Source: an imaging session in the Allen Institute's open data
# A resting visual cortex often falls quiet a fifth of a second after the picture goes

This mouse sat still for most of 74 minutes, and its visual cortex kept pausing. More than two thousand times, neurons in two visual areas, above all the deep ones, dimmed together for one or two tenths of a second and then rebounded. The clearest trigger was the disappearance of a pattern from the screen.

The experiment was designed to find neurons that fire when a prediction fails. But when an expected stimulus was left out, the circuit's main answer was a pause, and the rebound that followed could easily pass for anticipation. Another rule-breaking event recruited a small group of mostly deep cells, but they were probably responding to a flash of light.

## The circuit and the experiment

Primary visual cortex (V1) receives the eye's signals through the thalamus and exchanges them with its neighbour, the lateromedial area (LM). Predictive theories propose that such circuits learn what comes next and signal departures from it.

The mouse, a 104-day-old male, made the fast calcium indicator jGCaMP8s in the cell bodies of excitatory and inhibitory neurons alike. A two-photon microscope followed 977 neurons in V1 and 921 in LM, about 9.5 times a second. Each area was sampled at four depths from roughly 60 to 400 µm, probably spanning the top of layer 2 to upper layer 5. Activity is given as percentage change in fluorescence (ΔF/F).

This was nominally the first session of its series, and there was no task. For 28 minutes, drifting stripes (gratings) ran through a fixed sequence of directions: 90°, 45°, 0°, 45°, then a grey blank, each lasting 267 ms. In 140 of 1,248 cycles the third item was replaced by a blank, a 45° grating, a 90° grating or a stripeless screen, 35 times each. Before and after the sequence, 14 directions were shown spaced by blanks. Then came a rapid random stream of the same directions, and a single direction with gaps of varying length. The session ended with a grating of varying speed, unbroken but for 32 brief interruptions, a noise film and small patches. The mouse ran for only 5% of the time, and slowly, at a median of 4 cm/s.

## A cortex that pauses

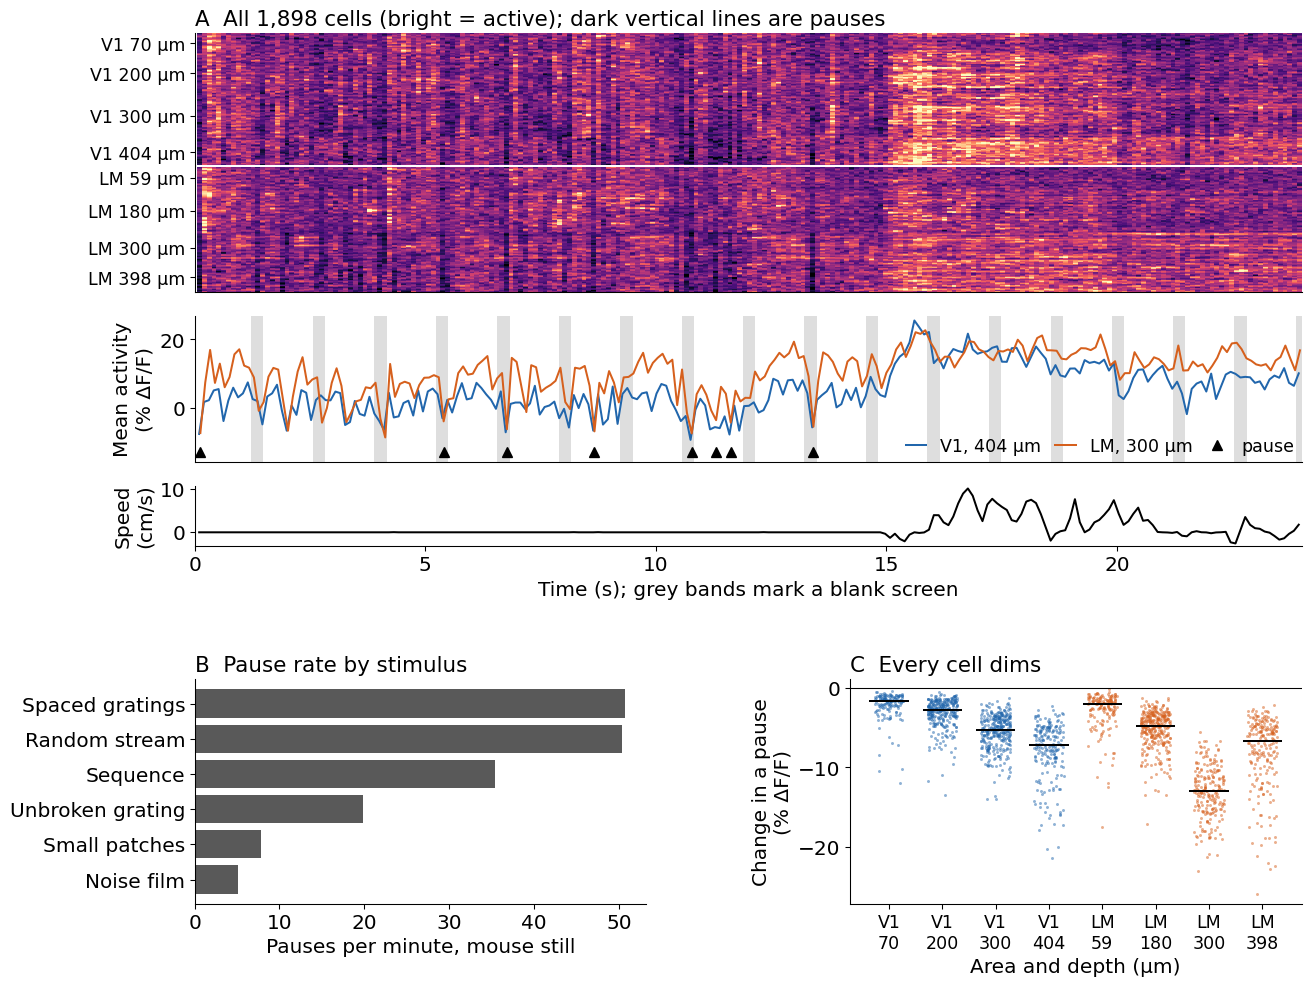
**1. V1 and LM pause together, most deeply in their lower layers.** A pause here means a fall to more than two standard deviations below the recent level in the mean activity of three planes: the deepest in V1 and the two deepest in LM. There were 2,155 pauses, against only 168 upward excursions of the same size. That lopsidedness belongs to those three planes. In the other five, bursts outnumbered dips about ten to one, and across all eight the two were about equally common. Pauses are the deep end of a continuum of dips, so their exact number depends on the threshold.

Averaged over pauses, all 1,898 cells dimmed (panel C). The median drop was about 2% near the surface and 5–13% at 300 µm and below. Pauses identified in LM alone were accompanied by dimming in every V1 cell, and those identified in V1 alone by dimming in 93% of LM cells. With the average response to the sequence set aside, deepest V1 and LM at 300 µm still rose and fell together, with a correlation of 0.75. Other pairings of depths across the two areas gave 0.2–0.6.

Locomotion nearly abolished the pauses during the sequence (panel A). The still mouse had 35 a minute, whereas 73 seconds of running contained one, where about 40 were expected. A dilated pupil without movement left the rate about the same. The protection was not absolute: during running in the opening minutes, among spaced gratings, equally large dips still came 28 times a minute, though they fell from a higher level.

In the still mouse, pauses came about 50 times a minute among spaced or randomly ordered gratings, 20 times with the unbroken grating and 5 times during the film (panel B). The blocks with few pauses came last, so elapsed time may contribute.

Anything that dims every cell raises the suspicion of an optical fault. Brain movement fits badly, since pauses were rarest during running. Blinks were less common in pauses than at other times. After the glow of the surrounding tissue was fully subtracted, 98% of cells still dimmed. Stray light from neighbours may nevertheless inflate the count of participating cells.

Electrode recordings supply a likely identity. In immobile mice, V1 produces a 3–6 Hz rhythm with silent periods of 50–150 ms. It vanishes with movement and often follows the end of a visual stimulus (Senzai et al., 2019, Neuron). Other work ties it to the loop between thalamus and cortex (Nestvogel and McCormick, 2022, Neuron). The pauses are probably those silent periods. Deep cells may lose the most because they have more ongoing firing to lose. Imaging at this rate cannot establish the rhythm's frequency, and the thalamus was not recorded.

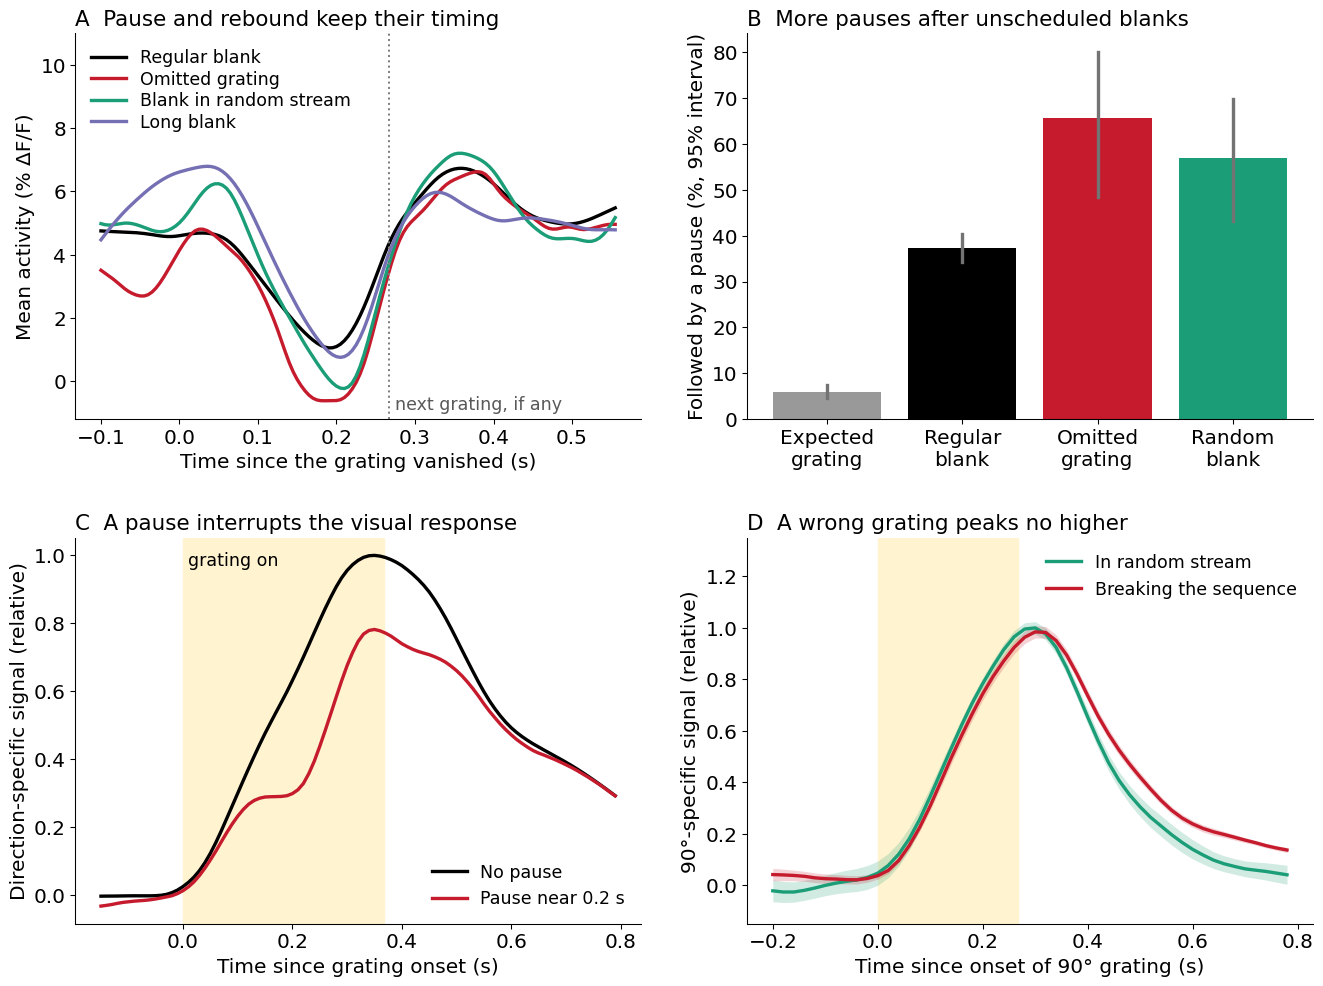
**2. A missing stimulus often triggers a pause, and the circuit recovers on its own clock.** When a grating vanished, average activity reached its lowest point 0.20–0.21 s later and was halfway back by 0.26 s (panel A). This was more than a response fading away. At 300 µm, activity fell about 7% ΔF/F below the level it held later in the same blank.

In the sequence, the next grating arrived at 0.267 s, so the population began climbing before it appeared. That looks like a learned expectation. Yet the climb had the same timing in blanks lasting 0.7 s or more, where nothing arrived, even before the sequence had begun. The rebound is timed from the loss of the previous stimulus, and the sequence happens to fit it.

An omitted grating was followed by a pause on 66% of occasions (21 of 32 with the mouse still). The figure was 37% for the regular blank and 6% when the expected grating appeared (panel B). The omission and the regular blank both follow a 45° grating, so the difference between them (p = 0.002) depends on something further back in time. However, a blank in the random stream did almost as well, at 57%, and could not be distinguished from the omission. At most four cells were reliably more active for the omission than for that random blank. The cells tuned to the missing 0° grating did not fill it in.

Repetition also let the circuit drop. When the 45° grating took the third place, so that the direction did not change, a pause followed 31% of the time. In the random stream, chance repeats led to pauses on 34% of occasions and changes of direction on 14%.

A plausible mechanism is that each new direction recruits fresh cells, which keep the network going. When no fresh drive arrives, inhibition and adaptation briefly win. The regular blank's weaker effect could reflect an expectation, but it showed no sign of being learned or of habituating. Pauses followed that blank on 31% of cycles in the first third of the sequence and on 44% in the last. Pauses after spaced gratings also grew commoner, so the high figure for the random stream, which came later, may partly reflect a drifting state.

**3. A pause briefly halves the visual signal.** The arrival of a grating could also trigger a pause, with the same delay of about 0.2 s. This happened on 161 of 817 spaced presentations in the still mouse. At that moment, the pattern of activity specific to the grating's direction stood at 48% of its usual strength (panel C; 95% interval 44–52%). This was measured in cells that played no part in identifying the pause. A uniform dimming of a few percent could not halve the difference between cells that prefer a grating and cells that do not, so this is good evidence that the pauses are neural.

The direction could be read from 140 cells on 48% of trials during a pause, against 64% at the same moment without one. Over the whole response the cost shrank to about five percentage points, because the tuned cells resumed firing. Presumably the input from the eye persists and restores the pattern once the network recovers. The response was already slightly weaker before the pause, so weak drive may also invite one.

**4. A wrong grating is represented at ordinary strength.** When 90° replaced the expected 0°, 22% of cells became more active. Their ordinary preferences largely explain this. The 90°-specific response was 0.96 times that to the same grating in the random stream in V1 (95% interval 0.86–1.07), and 1.03 times in LM (0.96–1.11; panel D pools both areas). Nor was the expected 0° grating muted: it evoked 1.04 and 1.07 times its random-stream response.

Two small results point the other way. The response to the wrong grating lingered, by up to a tenth of its peak. The blank ending that cycle also drew more pauses than usual, 59% against 37%, although it did so after an omission too (58%). Both results rest on 32 trials and are marginal.

Tuned responses did grow between the spaced blocks before and after the sequence. They rose 1.3-fold for the three rehearsed directions and 1.4-fold for the others, which suggests a general change of state or focus and gives no sign of learning specific to the sequence. That growth favours the later random stream. But within the sequence itself, the wrong grating evoked only about 5% more than the expected 90° grating that opened each cycle.

Other studies disagree among themselves. One found that unexpected orientations were amplified in V1 (Tang et al., 2023, Nature Communications). Another, with days of training, found no extra activity for substitutions, but did find it when a grating stayed on in place of the next one (2024 preprint, PMC10849505). Half an hour of passive viewing may be too little to build that kind of signal.

## What changes with depth

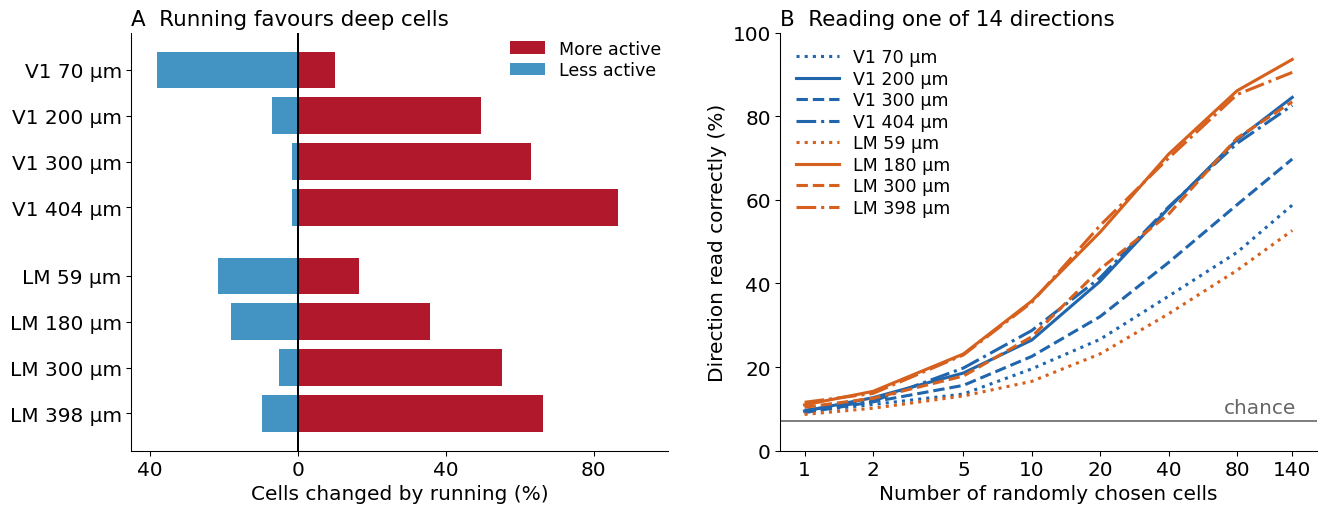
**5. Running lifts deep cells and often lowers those at the surface.** Overall, 50% of cells were reliably more active during running and 11% less active, but depth largely decided which (panel A). From the top of V1 downward, the excited share rose through 10%, 50%, 63% and 87%. LM repeated the gradient, with 17%, 36%, 55% and 66%. In the shallowest planes, suppressed cells outnumbered excited ones: 38% were suppressed in V1 and 22% in LM. The typical surface cell lost only 1% ΔF/F or less, little enough that changes in blood flow or focus could contribute.

The loss of pauses explains only a little of the deep cells' gain. Its median in deepest V1 was 5.8% ΔF/F, and 4.9% with the dips left out. Ten random cells from that plane distinguished running from stillness with a score of 0.87, where 0.5 is chance and 1 is perfect. Ten cells from either surface plane scored 0.7–0.8 within the sequence or the film, but only 0.5–0.6 when the readout had to carry over from one kind of stimulus to another.

The effect of running thus depended on what the mouse was watching. About 80% of surface cells tended downward when it ran during the sequence, but only 32–48% did so during the film. Across all cells, the running effects in those two settings correlated at just 0.36. One guess is that running adds steady excitation to deep cells while removing the rebounds that help drive surface cells at rest. The pupil widened by about half during running, so movement and arousal cannot be fully separated, and there were only four minutes of running in all.

**6. A few deep cells carry as much direction information as dozens of typical ones.** Ninety percent of cells showed some reliable preference among the 14 directions, most of them weakly. On trials not used for training, a simple readout named the direction correctly 59% of the time from 40 random cells, 87% from 140 and 95% from 320. Chance is 7%. The five most reliable cells, chosen on separate trials, reached 68%. The six best in the whole recording all lay in the deepest plane of LM, where direction explained 84–91% of the variation in their responses.

Forty cells gave about 70% in LM at 180 or 398 µm, 45–58% in the other planes below the surface, and only 33–37% at the surface (panel B). LM's cells were brighter than V1's, so its lead may be partly optical. Brightness is not the whole story, since the brightest plane, LM at 300 µm, was only middling. The likely basis is a minority of sharply tuned, dependable neurons among many weakly biased ones.

## Cells with narrow tastes

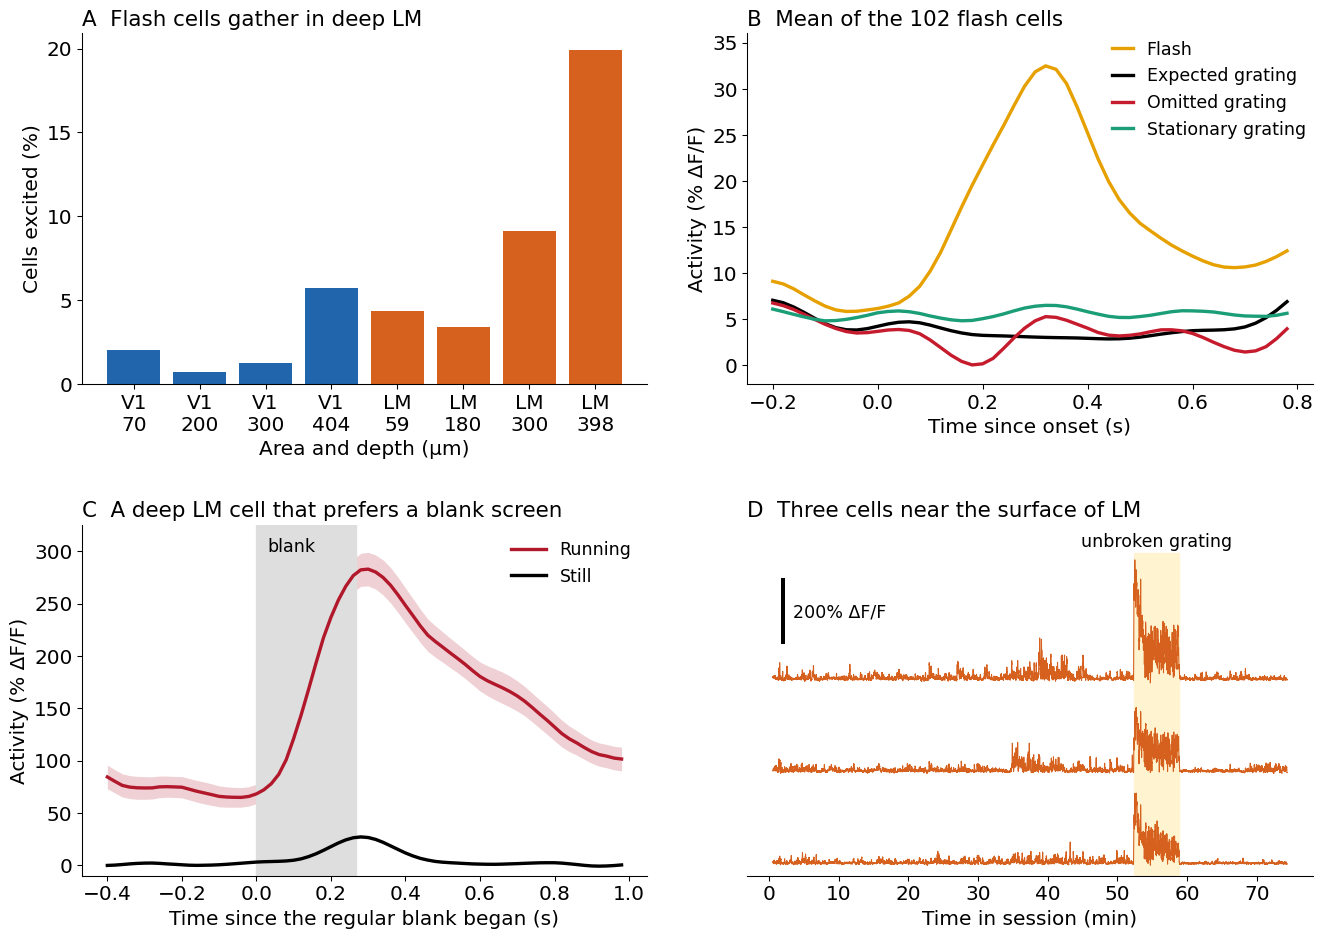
**7. A flash finds a distinct population in deep LM.** The stripeless replacement was nominally a halt of the grating's motion. Its recorded settings instead describe a uniform screen changing in brightness, and the eye agreed. The pupil constricted by 3.3% within 0.6 s, which it did not do for a truly stationary grating. Across cells, responses to the two kinds of halt were nearly unrelated (correlation 0.09). The event was almost certainly a flash.

It excited 102 cells more than either the expected grating or an omission did. They made up 20% of the deepest LM plane and only 2% of V1 (panel A). Their mean response was 25% ΔF/F, against 3% for the expected grating and 6% for a stationary one (panel B). The strongest responders did not tire over 35 presentations. They were scattered among unresponsive and suppressed neighbours, which screen light leaking into the microscope would not produce.

These cells look like detectors of surprise, but an equally rare event did little for them. The hundred strongest flash responders, picked without regard to the omission, gave 34% ΔF/F on separate flashes, about 10% for the omission and 5% for the expected grating. They more probably prefer large changes in brightness. Input from the higher visual thalamus is one possible source, and that is a guess. The flash never appeared outside the sequence, so a contribution from novelty remains untested.

**8. Some cells are nearly silent until their own conditions are met.** One deep LM neuron gave the session's largest response to a missing grating in the spaced blocks: 138% ΔF/F, against 24% for the average grating. It also fired in ordinary gaps and dropped whenever stripes returned, so it prefers a blank screen. Running multiplied that preference. After the regular blank it rose from near zero to 27% in the still mouse, and from about 70% to 283% in the running mouse (panel C). Yet running hardly moved it during the film. Suppression by contrast and excitation by running are known traits of VIP interneurons, which inhibit other inhibitory cells (Millman et al., 2020, eLife). This cell's type is unknown.

Three cells near the surface of LM averaged only 4–6% ΔF/F for most of the session. During the six and a half minutes of unbroken grating they averaged 68–118%, starting high and falling by about half or more within two minutes (panel D). They lay up to 390 µm apart, fluctuated together, and were about three times as active at the slowest drift as at the fastest. All three preferred stripes near that grating's orientation, and even brief gratings in their best direction drove them to 25–53%. The likeliest explanation is ordinary tuning: this block held their preferred stripes on the screen for minutes.

## What this session suggests

In this one resting mouse, a shared tendency to pause and rebound shaped activity in both V1 and LM, especially at depth. The tuned responses riding on it reported what was on the screen, with little regard for what should have been there. The rebound, the flash cells and the blank-preferring cell each resembled a predictive signal, and each had a simpler explanation in the stimulus or the animal's state. Why an omission provoked more pauses than the regular blank remains open, as does whether a trained or more active mouse would turn the circuit's quarter-second rebound into a real expectation.

